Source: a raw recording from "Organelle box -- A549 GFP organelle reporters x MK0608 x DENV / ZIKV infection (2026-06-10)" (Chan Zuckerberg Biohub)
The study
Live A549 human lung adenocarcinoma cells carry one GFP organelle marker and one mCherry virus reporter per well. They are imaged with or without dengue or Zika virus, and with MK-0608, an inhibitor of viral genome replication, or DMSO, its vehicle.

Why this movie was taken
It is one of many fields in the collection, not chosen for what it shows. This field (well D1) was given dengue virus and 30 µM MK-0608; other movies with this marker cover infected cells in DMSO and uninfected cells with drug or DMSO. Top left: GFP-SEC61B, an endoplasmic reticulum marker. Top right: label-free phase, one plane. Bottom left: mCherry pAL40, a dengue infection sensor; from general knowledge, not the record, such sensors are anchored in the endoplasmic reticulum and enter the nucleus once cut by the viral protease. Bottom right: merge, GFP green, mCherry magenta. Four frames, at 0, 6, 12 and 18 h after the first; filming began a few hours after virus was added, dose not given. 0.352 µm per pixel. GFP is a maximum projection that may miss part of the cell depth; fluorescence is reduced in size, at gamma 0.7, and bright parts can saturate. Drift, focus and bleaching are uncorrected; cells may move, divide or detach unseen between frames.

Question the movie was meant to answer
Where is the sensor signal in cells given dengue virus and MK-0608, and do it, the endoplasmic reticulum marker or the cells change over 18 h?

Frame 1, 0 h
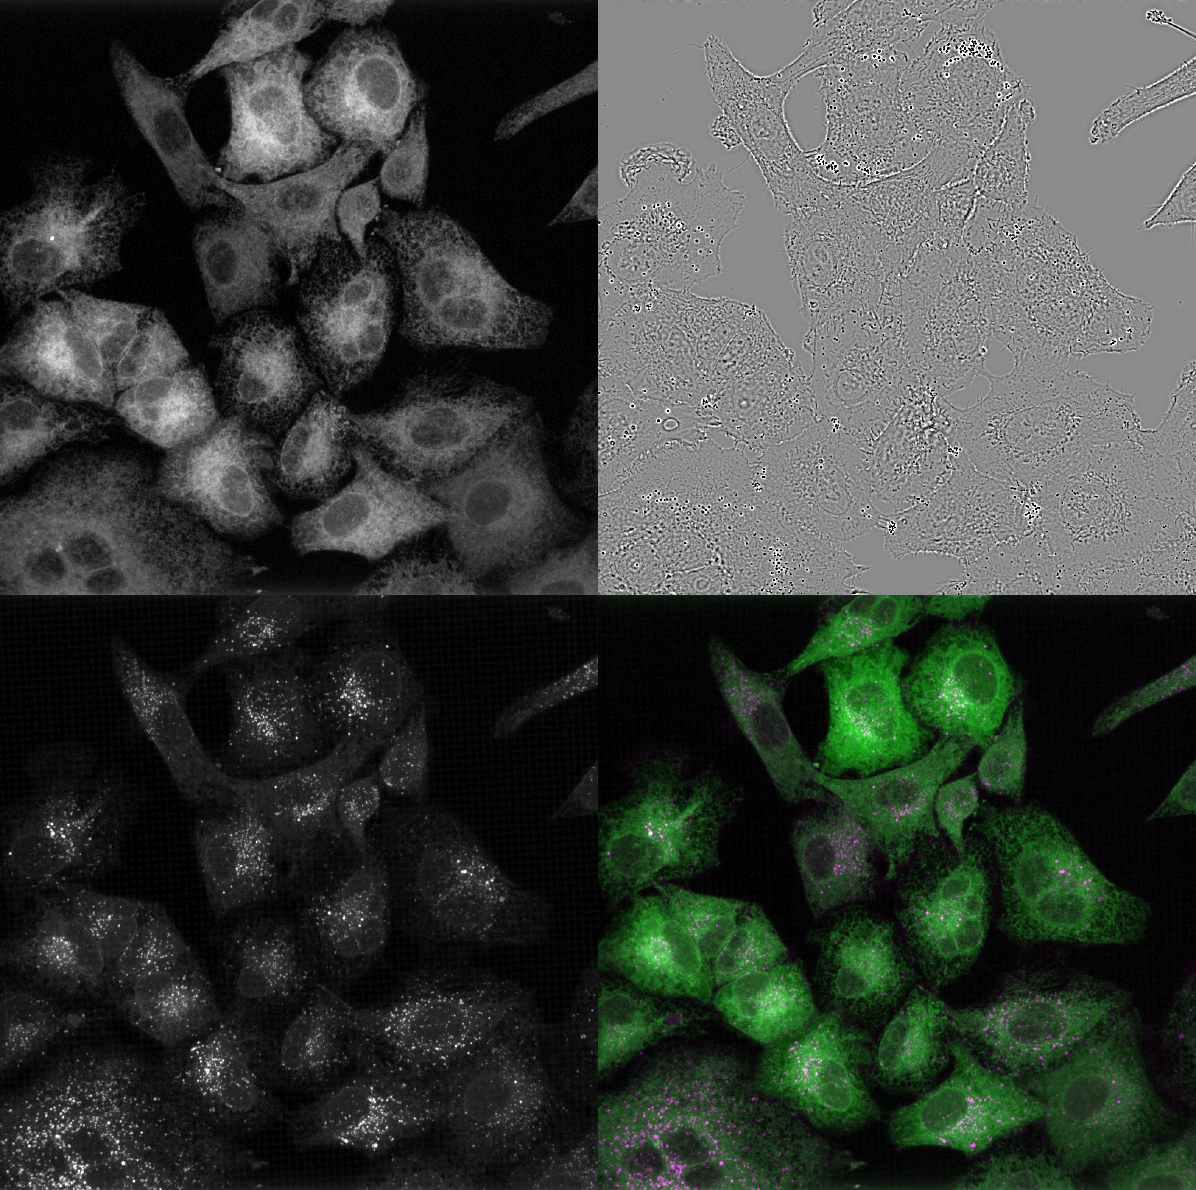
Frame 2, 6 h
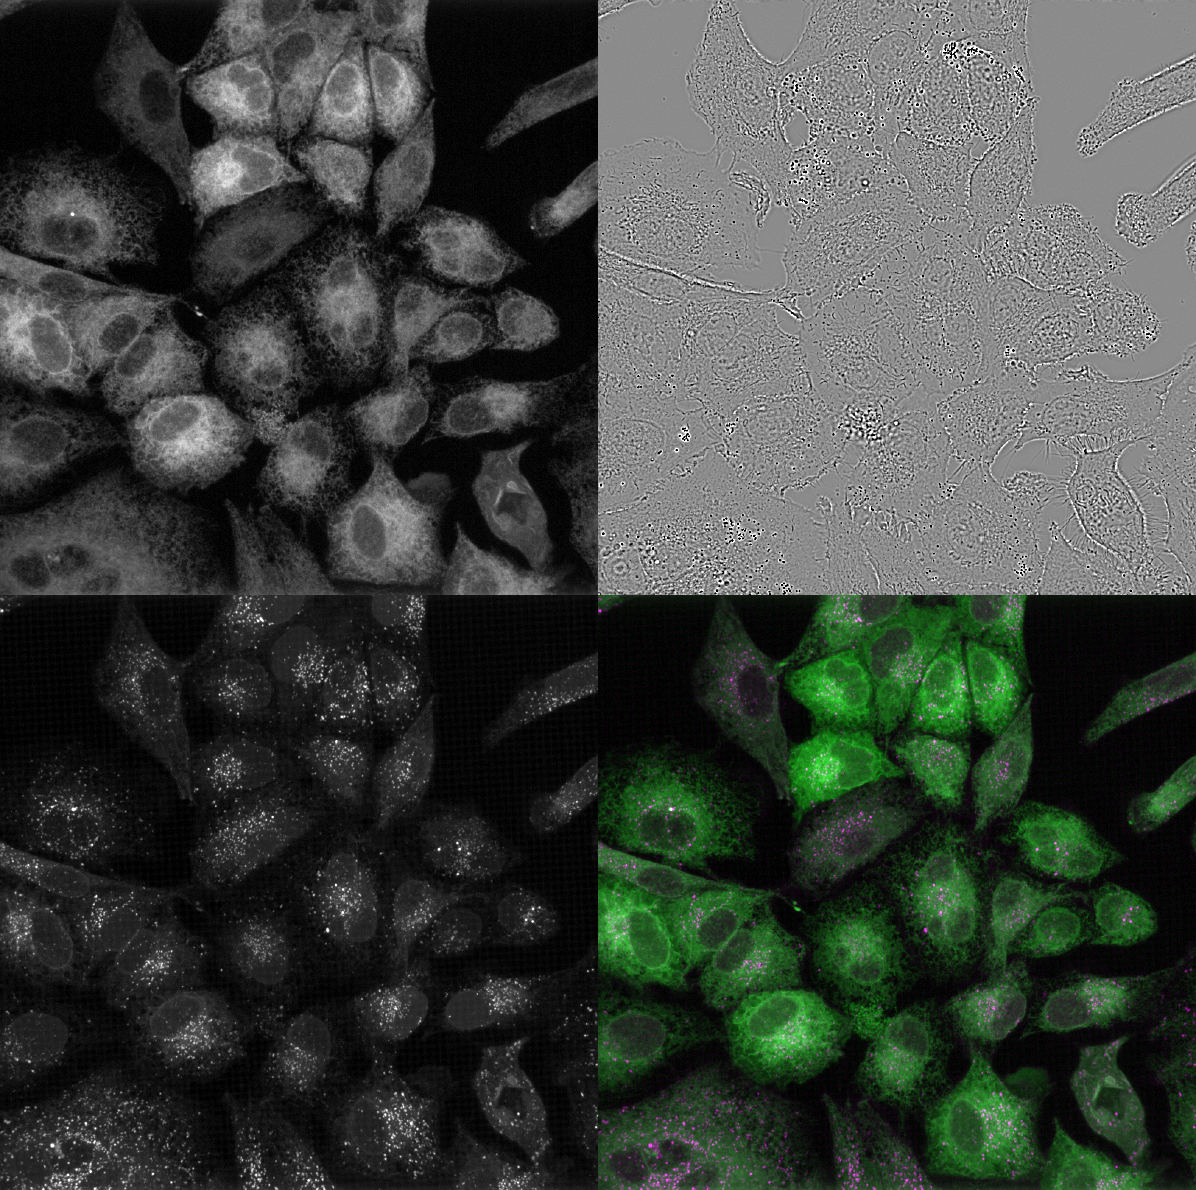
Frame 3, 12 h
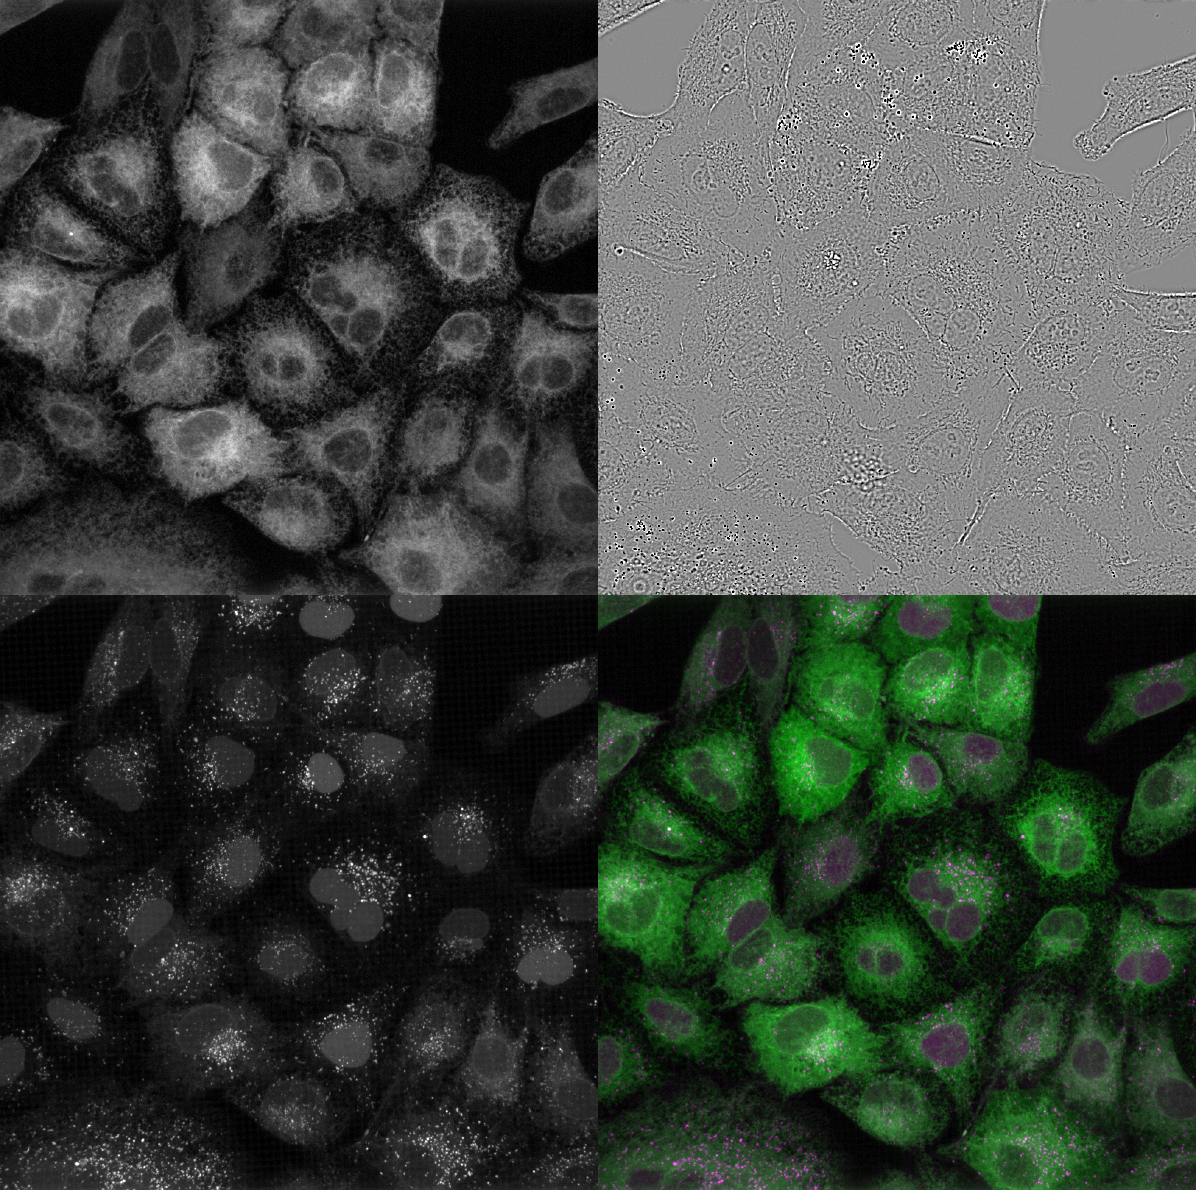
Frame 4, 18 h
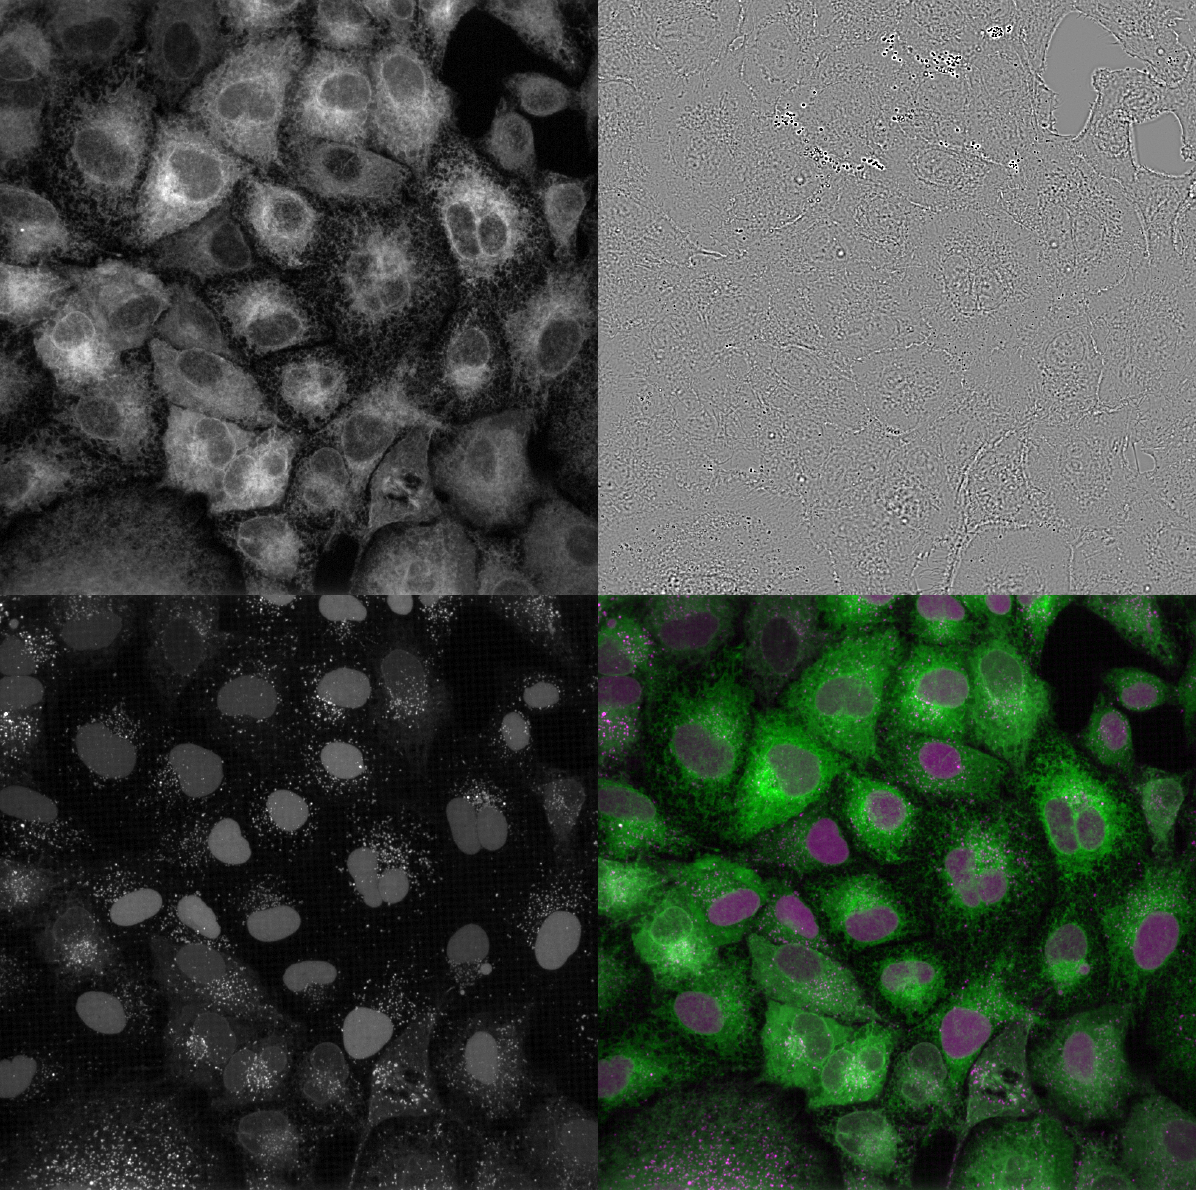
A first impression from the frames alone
Sensor enters nuclei late but broadly despite 30 µM MK-0608. Seen: nuclei are quiet at 0 and 6 h, many fill by 12 h, and about two thirds are well above cytoplasm at 18 h. Per the notes, uninfected fields do not fill, while infected DMSO fields fill about six hours earlier. Known: MK-0608 should block genome amplification but not translation of incoming RNA. Inference: either incoming genomes make enough NS2B-NS3 for slow, cumulative cleavage, or the polymerase block leaks. Because released sensor is stored in the nucleus, the reporter may integrate a small protease activity over time and read as positive without productive replication.

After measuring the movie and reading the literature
Dengue sensor fires despite drug, about six hours late
In one well of dengue-exposed cells given a viral polymerase blocker, a viral-protease sensor still filled 49 of 76 nuclei by 18 h, later than without the drug, while the dense clump of endoplasmic reticulum seen in most untreated infected cells was rare.

First, what is missing: viral RNA, NS3, virus dose, drug timing and replicate wells were not available, so the cause of what follows is inference. Raw data are one well per condition, four frames.

What is seen. Cells given dengue and 30 µM MK-0608 do turn the sensor on. Nuclei above twice the cytoplasm went 1/26, 4/29, 16/34, 24/36 in the main field and reached 25/40 in a second field of that well: 49/76 at 18 h, with 27/76 still negative. Uninfected cells stayed off with drug (0/43) or vehicle (2/41). Infected vehicle cells were at 67/71 by 12 h. The drug well is about one frame, 6 h, late and then slower (4.4 vs 9.1). Nuclei were picked on the ER panel, but not blind.

A second readout, not in the first report: with vehicle, the ER marker gathers beside the nucleus by 12 h (48/71 cells over the cut-off); with drug at 18 h, 7/76. At equal filling (N/C 5-12) it is 3/27 vs 29/42, in every field pair, cut-off and aperture tried. Against this: compared with vehicle cells at 6 h and similar filling, 0/18 vs 7/34 is not significant (p 0.053), and the index also flags 10/43 uninfected drug-treated and 3/41 uninfected vehicle cells. So sensor filling and ER gathering separate in this well, but elapsed time or lower virus dose may contribute.

Could processing produce it? Contrast is fixed, and a scale change cannot leave uninfected nuclei flat while moving signal from cytoplasm to nucleus. GFP is a projection that may miss depth: flatter or thicker cells could change the ER index, though not the sensor result. Up to 0.64% of GFP pixels saturate, in vehicle fields, which would shrink the gap. Six-hour spacing hides true onset. Fields of a well may overlap.

Inference: filling is a stored, cumulative readout of little protease; ER gathering needs more viral protein, as its need for viral synthesis suggests (PMC3366941). I favour incomplete block (about 55%), since published potency leaves room, and the flat start does not look like early translation of incoming RNA. Incoming genomes alone (about 20%) and a dose difference (about 12%) remain open.

Prior work: PMC9640912 gives the sensor-plus-ER design and onset; a coronavirus sensor stayed off under a nucleoside drug (PMC11203561). New is only the combination under MK-0608, in open papers searched. Next: replicate wells, strand-specific RNA and NS3 staining.

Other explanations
(1) Incoming-genome translation alone, full polymerase block: about 22%. For: ER gathering rare. Against: nearly flat 0-6 h, then steep rise; slow entry or a threshold could rescue it. Not tested. (2) Well-to-well difference in virus dose or cell state rather than drug: about 12%; one well each, cannot be excluded, and lower dose could give both late filling and little ER gathering. (3) Drug inactive: about 6%; against, slower than DMSO and no clump, but this depends on rival 2. (4) Direct drug effect on ER: about 3%; uninfected MK and DMSO medians are alike (1.73, 1.77), and the drug did not lower the >2.5 count. (5) Toxicity, mitosis or spontaneous leak: under 1%; uninfected MK 0/43. (6) Display, focus, bleaching: about 1% for filling. Bright-ER cells resisting filling: no correlation in the pooled MK fields (rho 0.05, p 0.69), although the bottom cluster does stay dim.

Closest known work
Nearest, all opened in passages. PMC9640912: ER-anchored DENV protease sensor plus ER marker, live; translocation from about 8 h, half-maximum about 14 h, rising with ER signal. Same readouts; no polymerase inhibitor in passages read. PMC11203561: ER-to-nucleus coronavirus protease sensor; molnupiravir at 4 h prevented significant translocation at 24 h. Same idea of sensor plus nucleoside drug; different virus, opposite outcome. PMC5697845: DENV protease nuclear biosensor; 2-CM reduced its readout. PMC4862633: MK-0608 (7DMA) on Zika in Vero; 1.7 log10 RNA drop at 22 µM, antigen almost blocked at 11 µM. PMC3366941: ER rearrangement at 12 h needs DENV protein synthesis. PMC10754076: flaviviruses gather ER into perinuclear compartments, driven by NS proteins. PMC11271582: NS4B inhibitors block replication-organelle formation. Abstract openings only: PMC6714791, PMC11915877. LEFT AS NEW: in the same live cells under a nucleoside inhibitor, sensor filling in 49/76 with ER gathering in 7/76.

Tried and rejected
Automatic GFP nuclei overcounted gaps between cells; its N/C>2 shares were lower (main 24%, C1_12 37% at the last frame) but in the same order. Red-only filled-nucleus finder missed obvious nuclei and flagged 6-11 false 'N/C>2' objects in some uninfected frames. Frame-wide ER clump counts: D1 8 and 6 at 18 h vs C1 39 and 36 at 12 h, but D1_4 already had 9 at 0 and 6 h and uninfected MK 8 at 0 h, so bright cells are counted too. Matching to DMSO 6 h did not reach significance. Bright ER as protection: not supported.

